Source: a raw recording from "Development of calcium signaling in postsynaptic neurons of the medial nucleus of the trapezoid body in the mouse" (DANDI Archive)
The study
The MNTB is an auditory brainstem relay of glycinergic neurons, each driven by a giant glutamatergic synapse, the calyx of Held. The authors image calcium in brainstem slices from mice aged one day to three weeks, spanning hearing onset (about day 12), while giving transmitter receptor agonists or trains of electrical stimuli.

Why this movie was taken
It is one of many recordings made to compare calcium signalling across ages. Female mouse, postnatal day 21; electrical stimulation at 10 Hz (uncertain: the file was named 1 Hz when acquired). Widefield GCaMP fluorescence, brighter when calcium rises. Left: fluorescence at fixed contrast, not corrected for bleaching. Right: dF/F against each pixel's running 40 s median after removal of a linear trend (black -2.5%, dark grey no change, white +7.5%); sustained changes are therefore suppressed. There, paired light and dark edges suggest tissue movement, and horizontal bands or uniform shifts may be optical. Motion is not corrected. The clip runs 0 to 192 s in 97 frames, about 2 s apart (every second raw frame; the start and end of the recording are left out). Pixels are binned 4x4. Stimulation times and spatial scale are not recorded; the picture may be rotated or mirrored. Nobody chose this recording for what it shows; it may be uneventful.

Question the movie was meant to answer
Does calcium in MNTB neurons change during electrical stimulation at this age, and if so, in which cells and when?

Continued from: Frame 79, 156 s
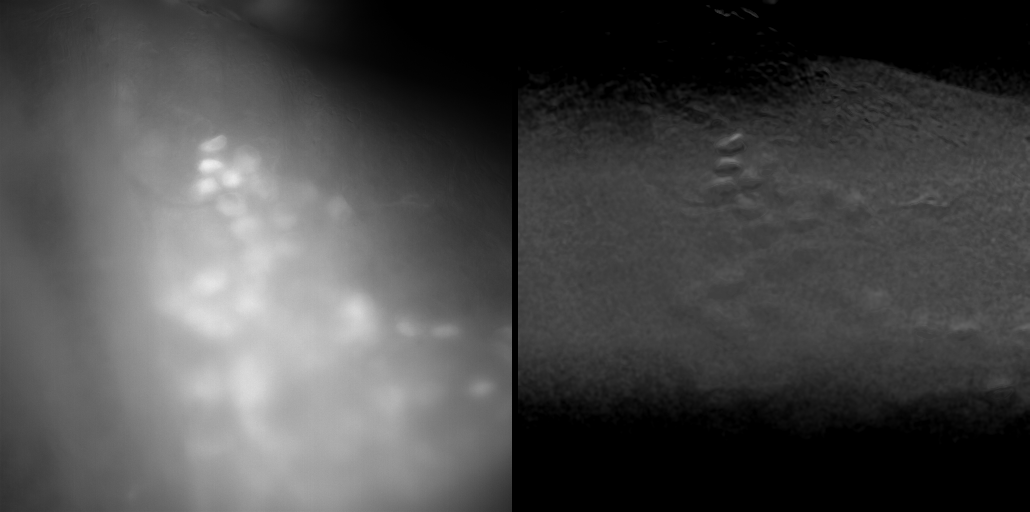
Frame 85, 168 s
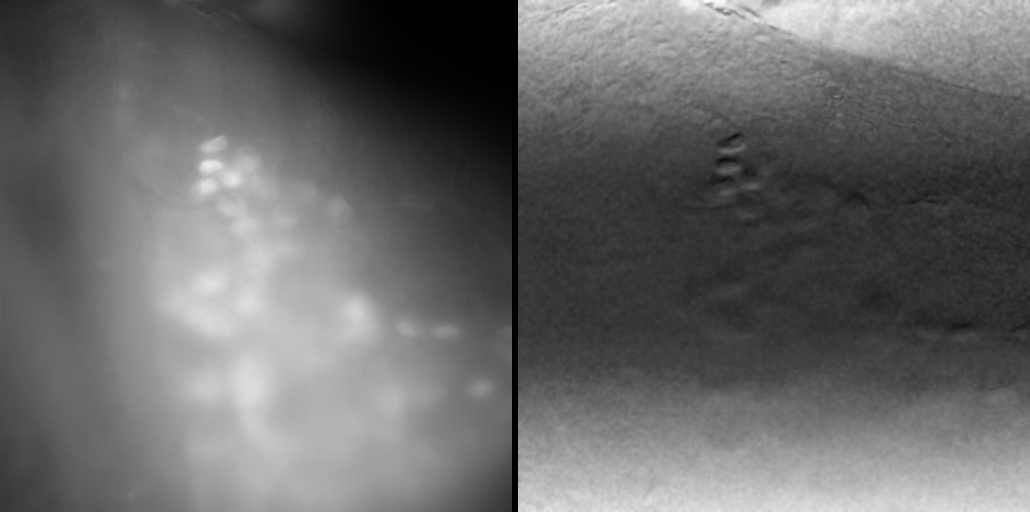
The MNTB neurons show no calcium rise attributable to calyx drive; the slice moves farther toward its margin, then swings back past its usual position. Paired edges on the upper somata strengthen unevenly to a peak at 162 s, fade by 164 s, almost disappear at 166 s and are clearly reversed at 168 s, matching the orientation seen at 136 s.

The large outlying neuron stays faintly bright to 162 s, loses that by 164 to 166 s and turns dark at 168 s. The rise and fall alone could pass for a synaptic calcium transient. However, the smaller outlying cells go from light to dark on the same schedule, and several deeper somata are dim at 162 s, so movement with slight defocus is likelier.

No soma stands out at 166 s, which argues against a large synchronous response then, within the running median's limits. The brightening at 168 s includes cell-free background, so it is probably optical.

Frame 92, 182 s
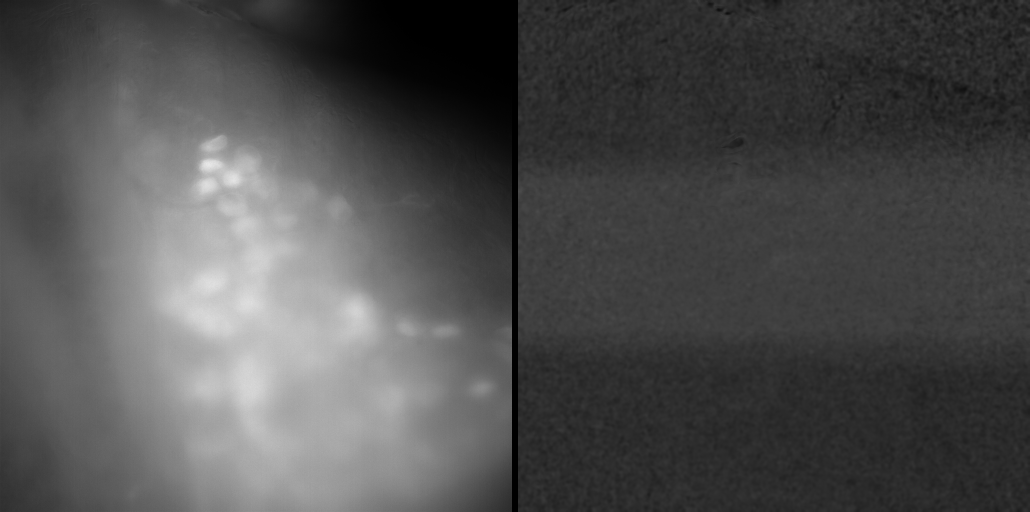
The MNTB neurons show no calcium rise attributable to calyx drive; the slice completes another swing toward its margin and returns. Paired edges on the upper somata and smaller outlying cells hold at 170 s, almost vanish at 172 s, appear reversed at 176 to 178 s, then fade by 180 s. By 182 s only a trace remains on one upper soma.

The large outlying neuron is dark until 170 s, faintly bright at 176 to 178 s and indistinct by 180 s. A brief calcium entry could explain that brightening by itself, but this cell also brightened with the swing toward the margin near 162 s and darkened with displacement the other way, so its signal probably follows position and focus. The strong brightening at 176 s includes cell-free background, so it is probably optical.

No soma stands out at 172 or 182 s, which again fits silence or undetectably small entry, though the featureless middle tissue suggests the running median is close to the current values.

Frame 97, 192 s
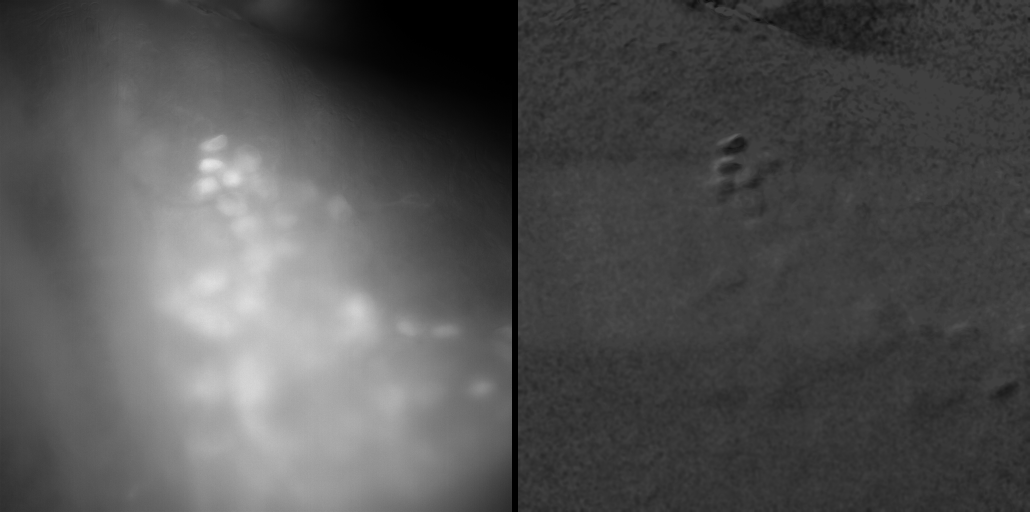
The MNTB neurons end the recording without a calcium rise attributable to calyx drive; the slice makes one more small swing. Weak paired edges return on the upper somata at 184 s as the tissue moves away from its margin, lose their order by 188 to 190 s as it drifts back, and sharpen in a different orientation at 192 s. By then one smaller outlying cell has a dark side while its neighbours carry faint light edges, and thin contrast lines the slice margin. Calcium falling in that one cell is possible, but its brightness above the surrounding tissue barely changes once its position is followed, so displacement, perhaps with slight refocusing, is likelier. The large outlying neuron barely changes. The brightening at 188 s includes cell-free background, so it is probably optical.

Over the whole clip, no soma shows a convincing transient independent of movement, so these frames offer no positive evidence of stimulation-evoked calcium. Brief mature spikes admitting little calcium would fit, but so would calyces that were never driven or failed to transmit, or neurons insensitive to stimulation. Slow rises may have been removed by the running median, and small ones masked by movement, so this is a non-detection rather than proof of silence.

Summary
Each MNTB principal neuron is driven mainly by one calyx of Held and relays that input as precisely timed glycinergic inhibition. Calcium can enter through voltage-gated channels during spikes and through some glutamate receptors, and pumps and buffers then clear it. In mature neurons spikes are brief, so each probably admits little calcium.

GCaMP marked a cluster of rounded somata, probably MNTB neurons, and none showed a convincing whole-cell transient. The slice moved throughout instead. It rocked toward and away from its margin, peaking near 34, 48, 64, 80, 106, 138 to 150, 162, 170 and 178 s. Beneath this it crept sideways in one direction, by about a quarter of a soma's width over the clip. Broad intensity swings included cell-free background while the middle rows of the image stayed nearly flat, so they were probably optical.

Somatic appearance also changed gradually, from the first half-minute onward. Several upper rings blurred and lost their dim centres, the topmost soma gained a sharper outline, most cells faded, and one small outlying soma became clearer. A slowly changing focal plane is the likeliest cause, with bleaching, because cells changed in opposite directions while the slice crept.

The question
The movie answers only partly: it shows no detectable fast, synchronous calcium response, but cannot show that none occurred. In two younger slices recorded on the same frame schedule and driven at 100 Hz (P7 and P14), neuropil and some somata brighten by several percent or more at about 92 to 96 s. Here the mid-slice tissue stays within about 1% of baseline throughout, and at 92 to 98 s several somata look slightly dim and none rises. If the train came at the same time, these P21 neurons gave no response of that size. The lower rate (10 Hz, or even 1 Hz) could account for this as well as age. The best candidate, the large outlying neuron at 62 to 66 s, follows the slice's movement and almost vanishes once that is followed.

Blank-looking frames, such as 74, 128 to 132 and 152 s, are weak evidence of quiet cells: the slice was in mid-slide, and the running median simply matched the current image. From 138 to 144 s, when position was held, no soma builds up signal. Stimulus times are not recorded, slow rises may be lost in the running median and small ones in movement, and unstimulated or failed calyces remain possible.

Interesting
1. One small soma beside the large outlying neuron gains contrast steadily from 0 to about 150 s: its excess over the surrounding tissue grows from about 8% to 11.5% of its light, while its neighbours fade. It could be a slow calcium rise in one cell, which the running median would hide. Refocusing is likelier, because its outline sharpens as its nearest neighbour's blurs (moderately sure). A calcium-insensitive red marker imaged with GCaMP, or z-stacks before and after, would decide.

2. Several upper somata are rings at 0 s but look filled or blurred by 126 s. Defocus probably explains this, but GCaMP entering the nucleus could signal declining health (low confidence). In neonatal cortical slices, GCaMP-filled neurons accompany cutting injury and do not join stimulus-evoked activity (PMC11232372). Confocal imaging with a nuclear stain and a viability dye would test it.

3. Resting brightness differs greatly between neighbouring somata throughout. This could reflect sensor expression, depth, resting calcium or damage, and the movie cannot separate them (sure of the difference, unsure of its cause). If the brightest, filled cells are injured, they may be the least able to answer their calyces. Ratiometric or lifetime calcium imaging, with recordings of spiking and calyx input from bright and dim cells, would show whether brightness predicts excitability.

